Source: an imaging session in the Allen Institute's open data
# Two kinds of somatostatin-cell activity, 75 µm apart, in the visual cortex of a running mouse

Somatostatin (Sst) interneurons of the visual cortex are often described simply. They ignore faint patterns, respond to large strong ones, and care little about orientation. In this mouse, the Sst cells 250 µm below the surface fitted that description. Many of those at 175 µm, recorded at the same moments, did not. They distinguished even the faintest patterns, were sharply tuned for orientation, and in about a third of cases were suppressed by strong, fast motion.

The two populations also parted ways over the hour. The deeper cells lost about three quarters of their response to an unchanging stimulus, while the typical upper cell lost nothing. In this patch of cortex, the activity of "the Sst population" depended on which depth was sampled, and when.

## The circuit and the experiment

From other work, most Sst cells in the upper cortical layers are Martinotti cells. They collect excitation from nearby pyramidal neurons and return inhibition to those neurons' dendrites. They also inhibit, and are inhibited by, interneurons that express vasoactive intestinal peptide (VIP). Millman and colleagues (eLife, 2020) found that VIP cells favour low contrast and are suppressed by high contrast, whereas nearly all Sst cells favour high contrast. Their Sst cells were at 275 µm in layer 4, however, and many pyramidal neurons at 175 µm in layer 2/3 preferred low contrast. That leaves open what the Sst cells living among those pyramidal neurons do.

Here, a female mouse of five and a half months expressed the calcium indicator GCaMP8s in Sst cells. Two fields in primary visual cortex, each 400 µm wide and one above the other, were imaged 43 times a second. By depth, the upper field lies in layer 2/3 and the deeper one probably near its border with layer 4. The cells also carried the light-gated channel ChRmine, although the session records no deliberate stimulation.

The mouse had no task. It watched gratings drift in eight directions, each for two seconds with one second of grey between them. One 14-minute block varied contrast from 5% to 80% at a drift rate of one cycle per second (1 Hz). The next varied drift rate from 1 to 15 Hz at 80% contrast. After six minutes of grey screen, both blocks were repeated in a new random order. On 26 scattered blank trials, no grating appeared. The mouse ran for 98% of the session, so everything below describes a moving animal.

Judging by the cells' responses, the logged stimulus times were one second late, and all timings here allow for that. Of 70 outlines the size of a cell body, 57 were distinct cells clearly governed by the stimulus: 25 upper and 32 deeper. Responses are given as a percentage of each cell's usual brightness above the surrounding tissue.

## 1. Deeper cells report contrast, while many upper cells are held back by it

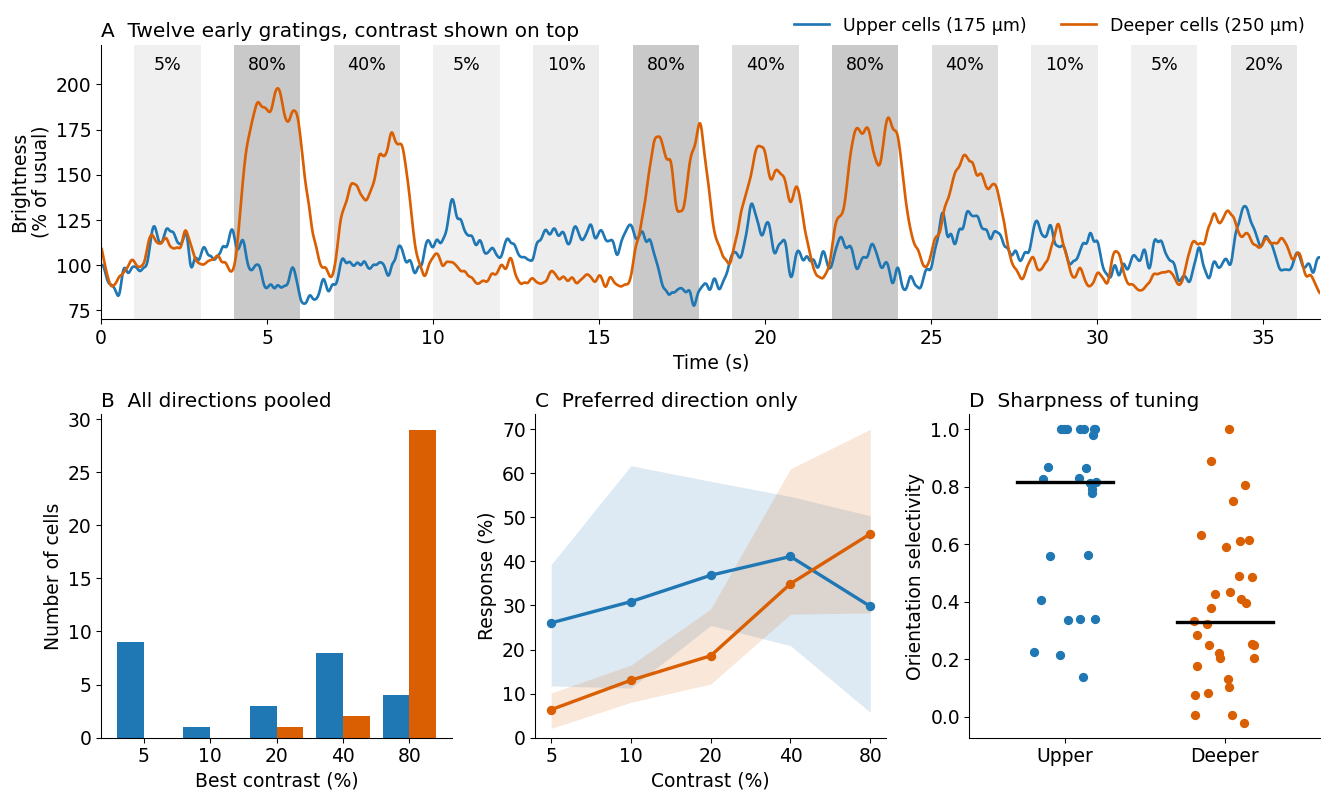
Averaged over directions, 29 of the 32 deeper cells responded best at 80% contrast. Only 4 of the 25 upper cells did, and 9 were most active at 5%. Most of those 9 were about as active on blank trials, so their preference mainly reflects suppression by stronger gratings. Thirty deeper cells were significantly more active at 80% than at 20% and below, and none was less active. In the upper field, 7 were more active and 10 were less.

The upper cells were not simply unresponsive. At its preferred direction, the median upper cell gave a 26% response at the lowest contrast, peaked at 41% for 40% contrast, and fell back to 30% at the highest. The median deeper cell climbed steadily from 6% to 46%. Upper cells also brightened by up to about 10% on blank trials, probably as they recovered from the previous grating. Measured against blanks, their response at the lowest contrast was about 16%, still twice that of the deeper cells.

The split remained whether or not the glow of the surrounding tissue was subtracted, and when all 70 outlines were included. It is a difference in proportions, since a few upper cells behaved just like deeper ones. It also softened with time: 15 upper cells favoured faint over strong gratings in the first half of the session, and 10 in the second.

One plausible mechanism is inheritance. An Sst cell largely follows the pyramidal neurons that feed it, and low-contrast preference is known to become rarer among those neurons with depth. If so, Sst inhibition in upper layer 2/3 is already at work when the image is barely visible.

## 2. Upper cells are sharply tuned for orientation

On a scale where 0 means equal responses to the preferred and the perpendicular orientation, and 1 means no excitation by the perpendicular one, the median upper cell scored 0.82. The median deeper cell scored 0.33. Each cell's preference was taken from one set of trials and its selectivity from another, so chance peaks do not produce these values. The gap was just as wide when only 80% gratings were compared, at 0.79 against 0.29.

Even at 5% contrast, the activity of 18 of the 25 upper cells depended significantly on the direction of the grating, compared with 11 of the 32 deeper cells. Upper cells mostly distinguished the axis of motion, and only weakly the two directions along it. Such tuning has a precedent: Ma and colleagues (Journal of Neuroscience, 2010) found Sst cells as selective as excitatory neurons. Here, though, only the genetic label identifies these pyramidal-like responses as coming from Sst cells.

Sharp tuning may also help to explain the first finding. Upper cells preferred low contrast more often when all directions were pooled than at their best direction, where only 4 peaked at 5% and 8 peaked at 80%. A plausible reading is that they receive narrowly tuned excitation together with broad inhibition that grows with contrast. At the preferred orientation the two would roughly balance, and elsewhere inhibition would win. Calcium signals can exaggerate selectivity by under-reporting weak firing, so the difference between depths is safer than the absolute values.

## 3. The deeper response halves about every 23 minutes

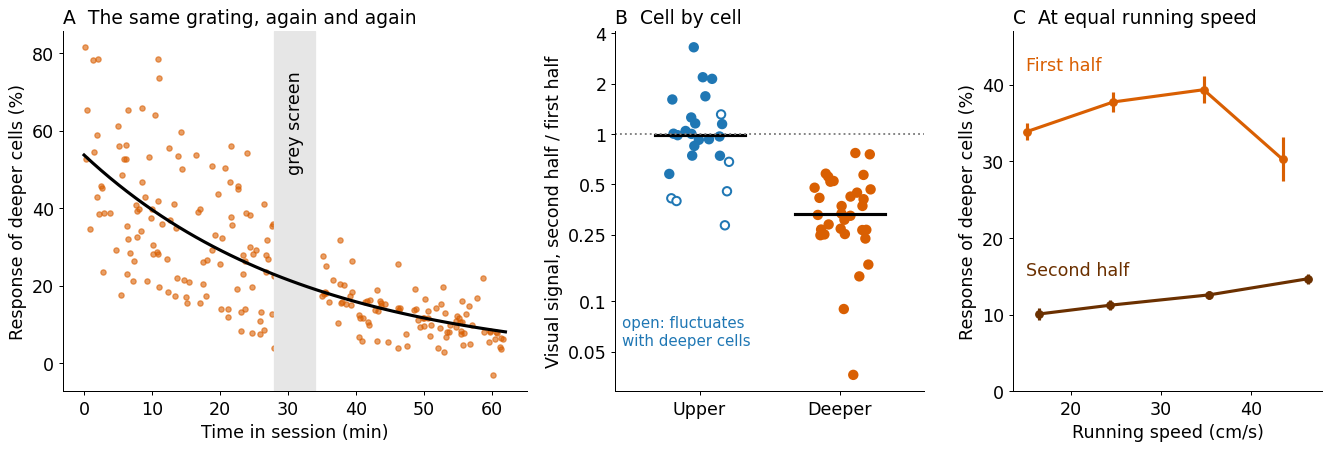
One stimulus, the 1 Hz grating at 80% contrast, appeared in all four blocks. The deeper population answered it with responses of 43%, 28%, 15% and 10% in turn. Every one of the 32 cells weakened. In the second half of the session, the median deeper cell kept 0.33 of its visual signal, meaning the part of its activity that differed reliably between gratings. The median upper cell kept 0.98, and five upper cells grew by factors of 1.6 to 3.3. Thirteen of the 25 upper cells came to respond significantly more to that same 1 Hz grating.

The deeper cells' decline was gradual, and six minutes of grey screen brought no recovery, although the pause was too short to show whether the decline continued through it. Their preferences survived, with a median correlation of 0.73 between tuning in the two halves.

Several ordinary explanations fail. The mouse sped up, from an average of 24 to 39 cm/s, but on trials matched at 20–40 cm/s the deeper response to strong gratings still fell from 38% to 12%. Within a block, faster running went with larger responses, if anything. The focus moved by only about 2 µm. Bleaching should have dimmed the cells, yet their median resting brightness held at 1.01 times its early value. Single cells ranged from 0.6 to 1.4, and the 17 that brightened faded nearly as much as the rest. A clouded eye should have hurt responses to faint gratings most, yet the upper cells kept those in full.

The cause remains unknown. Habituation is possible, but the known effect of familiarity runs the other way: over days, layer 4 Sst cells respond more to a familiar grating (Hayden and colleagues, Journal of Neuroscience, 2021). A slow change in arousal that running speed does not capture would also fit, and no pupil measurements were available.

The experiment itself may have contributed. Imaging light can activate and desensitise light-gated channels, as shown for the channel C1V1 (Neurophotonics, 2026), although those authors expect ChRmine to suffer less. An effect of the laser would explain why a rest from gratings did not help. It would less easily explain why most upper cells, which carry the same channel, were spared.

## 4. Deeper cells fluctuate as one group, and a few upper cells belong to it

When the same grating was repeated, the deeper cells had strong and weak trials together. In the first half of the session, with the effects of stimulus and running speed removed, the average correlation between two deeper cells was 0.28. Between two upper cells it was 0.05, and shuffled trials gave zero. Deeper cells more than 250 µm apart still correlated at 0.25. The difference held among the brightest cells, and a stricter removal of background glow left 0.19 against 0.06. As the deeper responses faded, their correlation fell to 0.12, perhaps partly because smaller signals are noisier.

Six upper cells followed the deeper group's fluctuations, with correlations above 0.3. They were not deeper cells seen twice, since each lay at least 25 µm to the side of the nearest one. Five of the six also preferred high contrast, and the same five faded, keeping 0.28 to 0.68 of their signal. The sixth preferred lower contrast and did not fade.

This hints that shared fluctuation, high-contrast preference and fading belong to one kind of cell, which is common at 250 µm and scarce at 175 µm. It also argues against an optical fault confined to the deeper field. The evidence is thin, however, resting on five cells singled out after the fact.

A common pool of excitatory input would explain the shared fluctuations, and the electrical junctions known to link Sst cells could reinforce them. Strong inhibition of upper cells by deeper ones should have set the two in opposition from trial to trial, and it did not appear. The populations correlated at 0.33 early on, mostly through the six coupled cells, while the other 19 were nearly independent of the deeper group. Over minutes, however, many upper cells gained as the deeper ones faded, so a slower or indirect opposition remains possible.

## 5. Drift rate divides the deeper cells

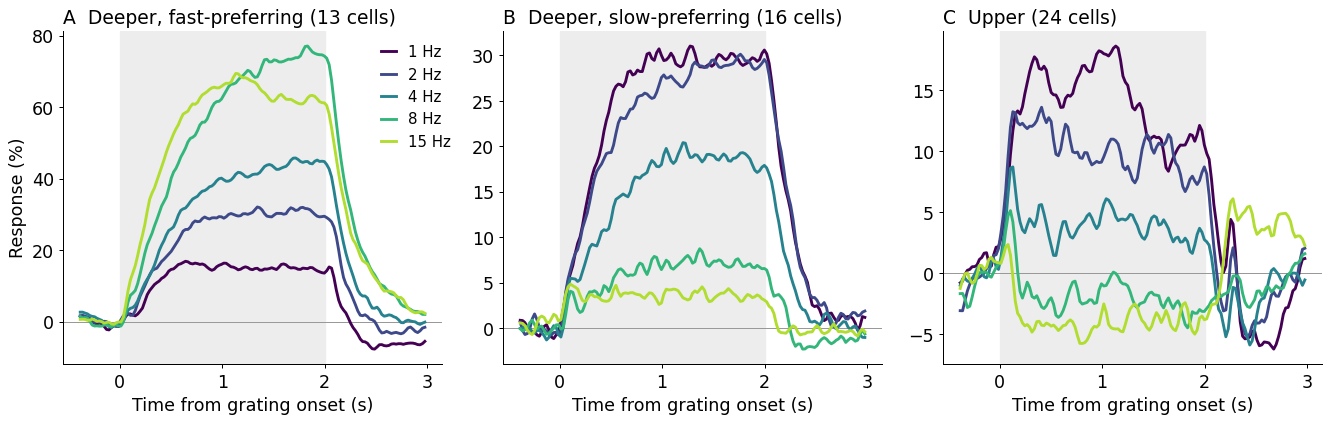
The deeper cells agreed about contrast but disagreed about speed. Thirteen significantly preferred 8–15 Hz to 1–2 Hz, and 16 preferred the reverse. From the slowest to the fastest grating, the first group's response rose from 14% to 57%, while the second group's fell from 26% to 4%. The sign of the preference was the same in both halves of the session for 29 of the 32 cells.

The two groups were intermingled, with no detectable clustering. Fast-preferring cells formed an especially tight ensemble. In the first half of the session, their trial-to-trial correlation was 0.49, against 0.28 among slow-preferring cells and 0.18 between the groups. The upper field was mostly slow: 18 of its 25 cells preferred slow drift and only 2 preferred fast. (The right-hand panel omits one unusual upper cell, described next.)

Neighbouring Sst cells therefore seem to sample different excitatory inputs, and not one local average. It is a guess that the fast group listens more to layer 4 or belongs to a different subtype. The Sst driver line is known to label some fast-spiking parvalbumin cells: at least 2–3% of labelled cells in layer 2/3 of this area, and 6–10% in other layers (Hu and colleagues, Frontiers in Neural Circuits, 2013). That could account for a few of the 13 cells, but hardly all.

## 6. Fast gratings suppress a third of upper cells, and slow ones delay recovery

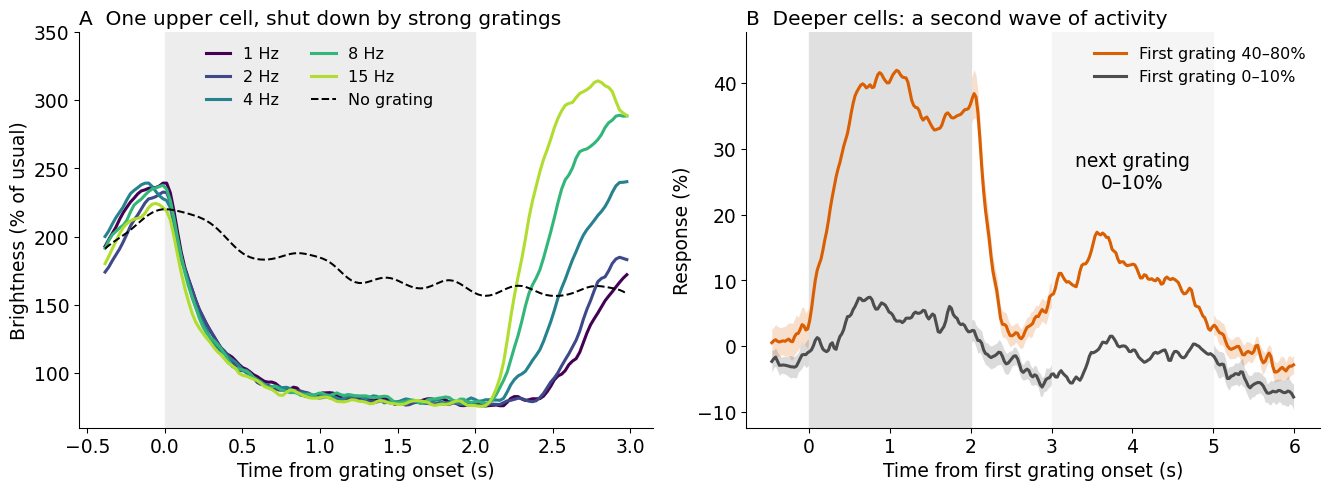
Fast, strong gratings pushed 8 of the 25 upper cells significantly below their level on blank trials. No deeper cell was suppressed in this way. When those gratings ended, 13 upper cells brightened, which deeper cells hardly ever did. In most, this looked like a return from suppression. Only one clearly overshot its blank-trial level.

That cell, shown on the left, was held at the same floor by all five drift rates. Yet its recovery depended on which one it had just seen. On average, it resumed activity 0.21 s after a 15 Hz grating ended, 0.39 s after a 4 Hz grating and 0.63 s after a 1 Hz grating. Its rebound was two and a half times larger after the fastest grating than after the slowest. Other upper cells showed a related after-effect. About half a second after a slow, strong grating, 18 of the 25 were less active than after a faint grating or a blank.

Something therefore outlasts a slow grating by about half a second. One candidate is an afterimage: slow bars dwell long enough to adapt the retina unevenly, whereas fast bars average out. A cell suppressed by contrast would stay quiet until that trace had faded. Lingering inhibition within the cortex could do the same.

The long grey period separated the depths too. In its first minute, 31 of the 32 deeper cells became less active, and through the pause most fluctuated little more than measurement noise, although the mouse ran at about 50 cm/s. Twelve upper cells became more active. Running is known to boost Sst cells mainly when they have a large stimulus to respond to (Dipoppa and colleagues, Neuron, 2018). That fits the deeper cells better than the upper ones.

## 7. A strong grating raises activity on the next trial

Adaptation would predict less activity after a strong stimulus. The deeper cells showed more. In the contrast blocks, their activity during a grating averaged 20% above baseline when the previous grating had been 40–80%, and 13% when it had been 10% or less. The increase was significant in 25 of the 32 cells, and none showed a significant decrease. Ten upper cells showed the increase too.

Leftover calcium cannot be the whole explanation. In the first block, shown on the right of the last figure, the signal fell almost to baseline within half a second of a strong grating's end. It then climbed again, starting before the next grating appeared. One trial later, the effect had largely gone. It did not detectably depend on whether the two gratings shared an orientation, and it survived allowance for running speed.

Early in the session, the lift was about the same size whether the next grating was faint or strong, and the rise evoked by that grating was no larger than usual. It therefore looks more like added activity than heightened sensitivity. Like the visual response itself, it faded, from 11 percentage points in the first half to 2 in the second. Excitatory synapses onto Sst cells are known to strengthen with repeated use, which could contribute. A few seconds of reduced inhibition from VIP cells is another possibility, but neither was measured.

## What this session adds

The measurements show a coherent deeper ensemble that signals strong patterns, stays more active for a few seconds after them and weakens over an hour. Above it lies a looser set of orientation-selective cells, many already active at the lowest contrast and favouring slow motion. If their output follows their calcium, the upper cells supply selective inhibition even for faint images and the deeper cells supply broad inhibition for strong ones.

This is one mouse with one field at each depth, so it cannot establish a general rule about layers. Nor does it show that the groups are molecular subtypes. Bugeon and colleagues (Nature, 2022) found that interneuron subtypes differed in their dependence on brain state, but not significantly in their visual responses. They did not compare grating contrasts or drift rates, however, so either molecular identity or position in the circuit could underlie the differences here. Identifying these same cells by their gene expression, and repeating the hour in a mouse without ChRmine, would test both the division and the fade.

